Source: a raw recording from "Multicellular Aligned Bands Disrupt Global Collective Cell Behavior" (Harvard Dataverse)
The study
The authors confine cells to printed circular collagen islands on soft gels and study how the cells organise and behave as a group over days in culture. The cells here are taken to be primary pig aortic valve interstitial cells (inferred from the paper; files are unlabelled). The island is nominally 400 µm across, on a polyacrylamide gel of about 20 kPa.

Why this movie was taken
It is one of several islands imaged daily to examine the effects of calcium depletion, with 1 mM EDTA given from 24 or 48 h after seeding. This island is in the 48 h group; EDTA is inferred to have been added just after frame 1 and stayed to the end. Single panel, 20x phase contrast, no fluorescent marker; 0.70 µm per pixel, field 694 µm. Three frames: culture day 2 (0.0 h), day 3 (23.2 h) and day 4 (46.9 h). Day 1 was not included. Single cells cannot be followed between frames; focus, contrast and position vary between visits and frames are not registered. Images were binned 2x2, evened for background and given one fixed contrast. There is no untreated island in this file.

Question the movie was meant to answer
How do the arrangement, shape and coverage of cells on the island compare before and after calcium depletion, if they differ at all?

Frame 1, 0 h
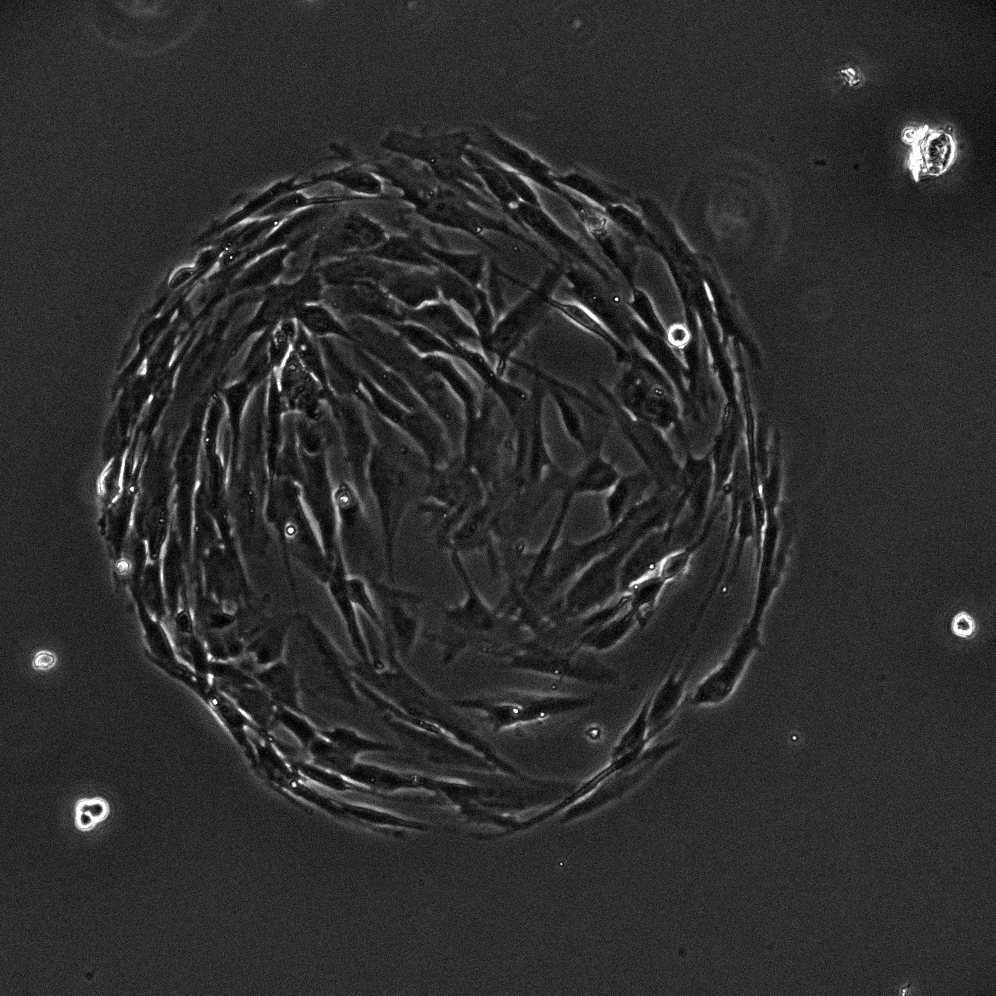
Valve interstitial cells are the fibroblast-like cells that maintain the heart valve's matrix. Here they grip collagen through integrins and pull on the soft gel with actomyosin, while the bare gel around the island gives them little to adhere to. In other work such cells link through cadherins, which need extracellular calcium to hold, so contraction can be passed from cell to cell. EDTA binds calcium, and also magnesium, which integrins use. The experiment therefore probes how far group order depends on cell-cell junctions, though adhesion to collagen could suffer too. With about 1.8 mM calcium in typical medium, 1 mM EDTA would probably lower free calcium rather than abolish it.

Now, on day 2 and before EDTA, the cells are well spread and strongly organised by the boundary of their island, which measures about 480 µm across. Spindle-shaped cells run along the edge, several deep on much of the rim but thinned to one or two strands on part of it. On another stretch, packed several deep, the cell margin bows inward by about 10 µm, so the sheet may already be pulling in there, or the collagen print may be incomplete. Inside, order breaks up: cells fan out from an off-centre focus, others cross at angles, and bare collagen remains between them, so the island is not yet confluent. Few cells on the island are rounded, which argues for sound adhesion at baseline. Phase contrast cannot show the junctions or forces themselves.

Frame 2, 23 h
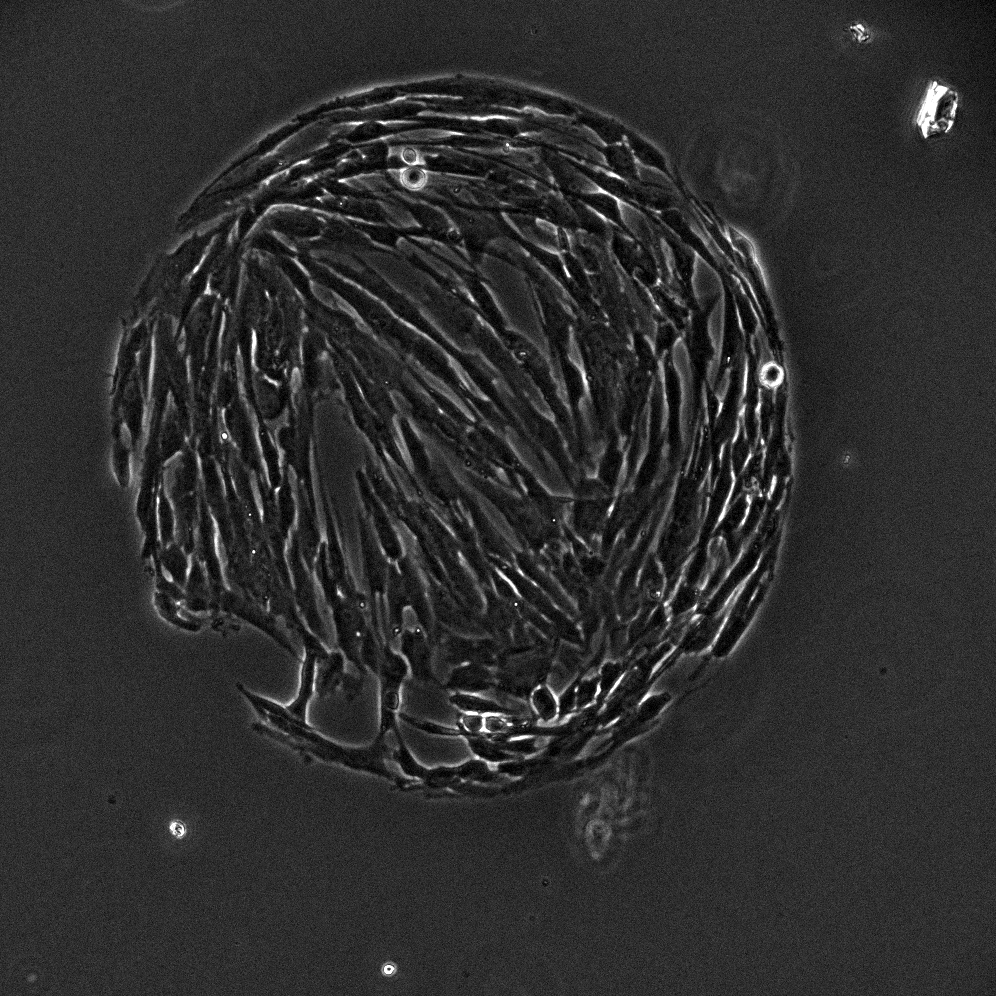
Over the day after EDTA was presumably added, the valve cells did not disperse. They filled in and aligned further. Long spindles now run side by side across the interior, fanning from the off-centre focus and converging again at a second focus near the opposite margin. Interior alignment, on a scale from 0 to 1, rose from about 0.4 to 0.75, and much of the bare collagen is covered. The rim is still circumferential away from one torn margin, and the stretch that was only one or two strands thick is now several cells deep. Division, migration and elongation could all contribute, and so could junctions that persist in the remaining calcium. Crowded spindles can also align by contact alone, and sister islands in this group filled in and aligned between days 1 and 2, before their EDTA.

The torn margin is the one already bowed inward on day 2. There the layer has pulled back up to about 60 µm, leaving a smooth, inward-curving edge and thin cell bridges to a remaining rim strip, which suggests a tensed sheet whose cells still hold one another. Weaker collagen adhesion, an incomplete print or contraction outgrowing adhesion could explain this. EDTA is not required: two sister islands had gaps between sheet and rim before their EDTA. Few cells have rounded, so adhesion failure is local, though EDTA could still have enlarged it.

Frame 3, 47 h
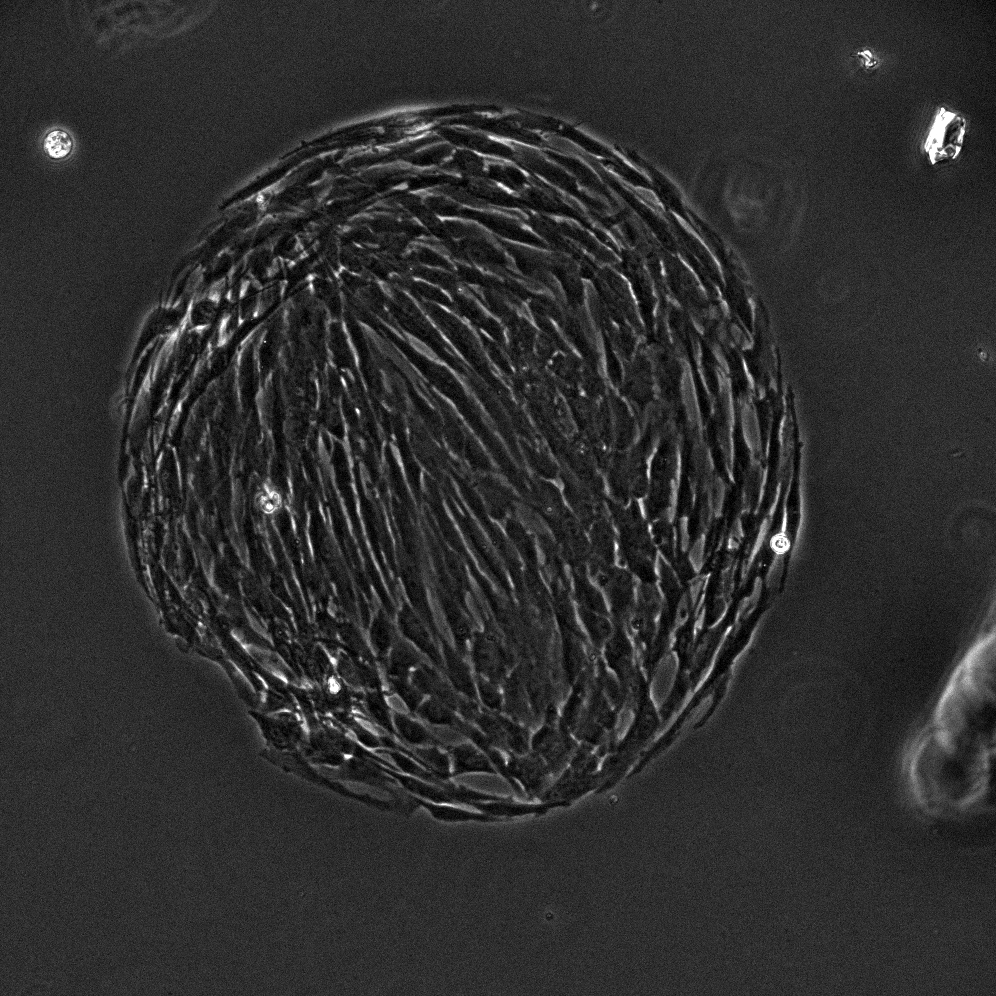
The valve cells have largely repaired the torn margin and packed the island close to confluence. Where the layer had pulled away, spindles now fill most of the space between the sheet and the rim strip, leaving a shallow notch and a few slivers of bare collagen. Migration into the gap and division could both have closed it. Cells evidently still grip collagen, which weakens progressive integrin failure as the explanation for the tear. EDTA binds calcium far more tightly than magnesium, so magnesium for integrins was probably largely spared.

The interior spindles are slightly more closely packed, and their alignment has edged up to about 0.8. They still run between two foci: one stays in its sector, while the other now lies almost at the opposite rim, where only a few strands follow the edge. Near that second focus some cells are broader and less aligned. Compared with day 2, coverage and order have therefore increased despite the presumed EDTA. Junctions may survive: in mouse fibroblasts given N-cadherin, 0.8 mM calcium, about what EDTA might leave here, supported aggregation nearly as well as 2.1 mM [PMC3847041]. Alternatively, crowding and the boundary suffice, since other fibroblasts kept to the edge of circular patterns with few junctions or after calcium chelation [PMC8478414]. Without an untreated island, slower or weaker ordering cannot be excluded.

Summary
Valve interstitial cells grip the collagen island through integrins and pull on the soft gel, while the island edge steers their alignment. Cadherin junctions, known to need calcium, could share tension between cells. On day 2 (0 h), before EDTA, spindles already followed the rim, but the interior was patchy: cells fanned from an off-centre focus, crossed elsewhere and left bare collagen, and one margin already bowed slightly inward. By day 3 (23.2 h), with EDTA presumably present, longer, more parallel spindles filled much of the interior, running between two foci, and a thin stretch of rim had thickened. At the bowed margin the sheet had pulled in by up to about 60 µm, leaving a smooth concave edge and cell bridges to a rim strip. By day 4 (46.9 h), cells had largely refilled that gap and the island was near confluence, with packed spindles inside a circumferential rim. Division, migration and elongation could each have contributed. Group order thus grew despite the treatment, although one margin failed for a time.

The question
The movie answers this partly. The before-and-after comparison is clear: coverage was incomplete on day 2, greater on day 3 except at the torn margin, and nearly complete on day 4. Interior cells went from mixed orientations to long, largely parallel spindles, then to slightly more tightly packed ones; their alignment rose from about 0.4 to 0.75 to 0.8 on a scale from 0 to 1. The off-centre fan and a largely circumferential rim were present in all three frames. Widespread rounding or dispersal did not appear. What EDTA did is not answered: its addition is inferred, free calcium and junctions were not measured, and there is no untreated island. The tear cannot be assigned to EDTA, because its margin was already bowed inward and two sister islands had margin gaps before their EDTA. Outcomes also varied: one of those islands shrank to a small cord after EDTA, and two islands treated from 24 h became sparse by day 4. Slowed ordering, or a tear enlarged by EDTA, remains possible.

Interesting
1. The interior fan is one of a pair of orientation defects. Two +1/2 defects were present on days 3 and 4, whereas on day 2 only the first was settled. Spindle-shaped cells in a disc are known to form two, with lowest elastic energy at about 0.67 of the radius [PMC8767198]. Here one stayed at 0.65 to 0.77, while the other went from 0.69 to 0.90. I am confident of the pair, but not of why one sits so near the rim. Hourly imaging of many islands with and without EDTA would test whether weakened junctions let defects drift outward.

2. The rim strip may behave as a separate, tensed cable. It stayed in place on day 3 while the sheet behind it withdrew, joined only by bridges, and a sister island showed a similar strip and gap before its EDTA. This is a guess, as the strip may simply have adhered better. Traction maps, laser cuts and actin or paxillin staining, with and without EDTA, would distinguish these.

3. Broader, less aligned cells on day 4, near the second focus, could reflect the orientation defect itself, a distinct contractile state, a second layer or locally weaker junctions. I am unsure, since phase contrast cannot separate these. Confocal staining for α-smooth muscle actin, cadherins and nuclei would help.

